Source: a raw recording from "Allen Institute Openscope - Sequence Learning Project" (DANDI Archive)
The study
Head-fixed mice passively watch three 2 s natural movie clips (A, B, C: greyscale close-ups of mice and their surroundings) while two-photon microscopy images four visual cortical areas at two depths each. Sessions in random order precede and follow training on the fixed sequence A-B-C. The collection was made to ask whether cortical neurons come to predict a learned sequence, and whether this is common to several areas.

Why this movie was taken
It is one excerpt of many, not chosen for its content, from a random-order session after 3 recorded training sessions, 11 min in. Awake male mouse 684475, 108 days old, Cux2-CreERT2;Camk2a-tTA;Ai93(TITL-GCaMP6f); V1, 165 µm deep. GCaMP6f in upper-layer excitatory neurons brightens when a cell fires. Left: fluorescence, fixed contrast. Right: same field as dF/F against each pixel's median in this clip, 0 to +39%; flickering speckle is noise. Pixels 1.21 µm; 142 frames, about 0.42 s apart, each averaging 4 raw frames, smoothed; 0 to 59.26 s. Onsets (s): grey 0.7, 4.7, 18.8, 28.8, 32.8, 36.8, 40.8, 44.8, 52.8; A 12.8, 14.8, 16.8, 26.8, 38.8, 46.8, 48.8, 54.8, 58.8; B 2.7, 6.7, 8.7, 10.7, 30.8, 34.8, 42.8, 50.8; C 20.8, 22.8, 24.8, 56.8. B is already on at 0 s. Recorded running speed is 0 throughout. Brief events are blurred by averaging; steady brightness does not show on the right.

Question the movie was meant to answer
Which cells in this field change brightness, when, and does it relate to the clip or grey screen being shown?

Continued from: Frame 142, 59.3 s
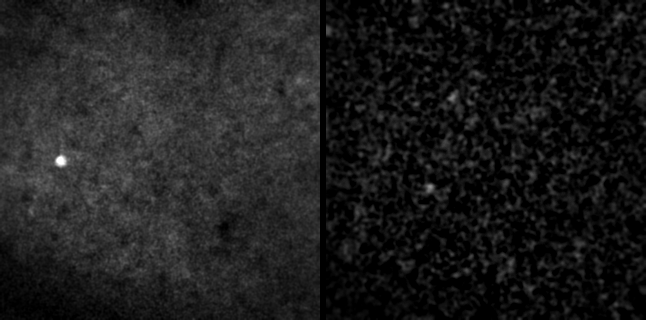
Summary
Layer 2/3 excitatory neurons in V1 combine visual drive with local and higher-area input, while inhibition keeps firing sparse; in other mice too, a natural image activates only a small percentage of V1 neurons [PMC7018721]. Spikes admit calcium, which brightens GCaMP6f and then clears over hundreds of milliseconds. Throughout this stationary minute most neurons stayed near baseline, with small groups firing briefly in turn. A left-edge and a central neuron fired together near the close of every B, around 0.8, 4.6, 8.8, 10.5, 12.6, 32.8, 36.6, 44.6 and 52.5 s, then usually cleared their calcium within about a second. During every C, a right-side neuron fired early (21.4, 23.5, 25.2, 57.2 s) and a neuron below the burster slightly later (21.9, 24.0, 25.6, 58.0 s), with a weaker companion, probably as changing images engaged different cells. An upper-central neuron fired weakly just after six of nine A onsets. The very bright burster fired near 1.7 and 18.9 s, lighting its dendrites as well; both events fell in or at the edge of grey, but seven other grey screens brought none. Many other events were single or inconsistent, such as the upper-edge neuron at 43.7 s, and may be spontaneous.

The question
The movie answers this for a few cells. The late-B pair was active in nine of nine B endings, whether grey, B or A followed, rose before the clip ended, and stayed dark late in A and C. The right-side, left-edge and companion C cells each responded in four of four C clips, the left-edge one also weakly in A at 39.9 s. The upper-central cell was clearly lit only within 0.5 s of A onset (15.1, 27.3, 39.1, 47.1, 55.1, 59.3 s), and a cell cut by the upper-left edge only during A; both are weak but exceed what shuffled clip labels give. No neuron followed grey onset reliably. Onsets are blurred by averaging. Nothing here demonstrates sequence prediction. In an excerpt of this field from before training, a cell at the central neuron's position already fired late in all six B clips, and one at the right-side neuron's position early in six of thirteen C clips, so training need not have created these preferences.

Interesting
1. The burster's first event exceeded the 39% dF/F ceiling for about 2 s and took until about 7.6 s to clear; its second peaked near 30% and was nearly clear by 20.2 s. The first probably reflects a larger calcium load or continued firing; its steady brightness could mean high indicator expression or raised resting calcium. The difference is clear, the cause uncertain. Targeted electrical recording with a calibrated calcium indicator would separate these.

2. The late-B pair nearly coincides, but the central cell was nearer its peak first at 0.4, 8.4 and 52.5 s and stronger at 12.6 s, while which cell faded first varied. The two B clips that directly followed another B gave weaker responses in the left-edge cell, which may be adaptation. The cells may share image preference, with variable spike counts; direct coupling is possible. I am confident of their joint activity, less of its order. Faster imaging, scrambled B frames and paired recording would test this.

3. Signal between cells rose under unchanging grey (29.4 to 30.7 s, 45.8 to 46.7 s), and across the movie such changes were about three times larger in bright than in dark tissue. Changing screen light adding evenly to the image cannot easily explain this; spontaneous neuropil activity, perhaps linked to arousal, or focus drift could. My confidence in a neural origin is low. Pupil tracking plus a calcium-insensitive reference fluorophore would help decide.

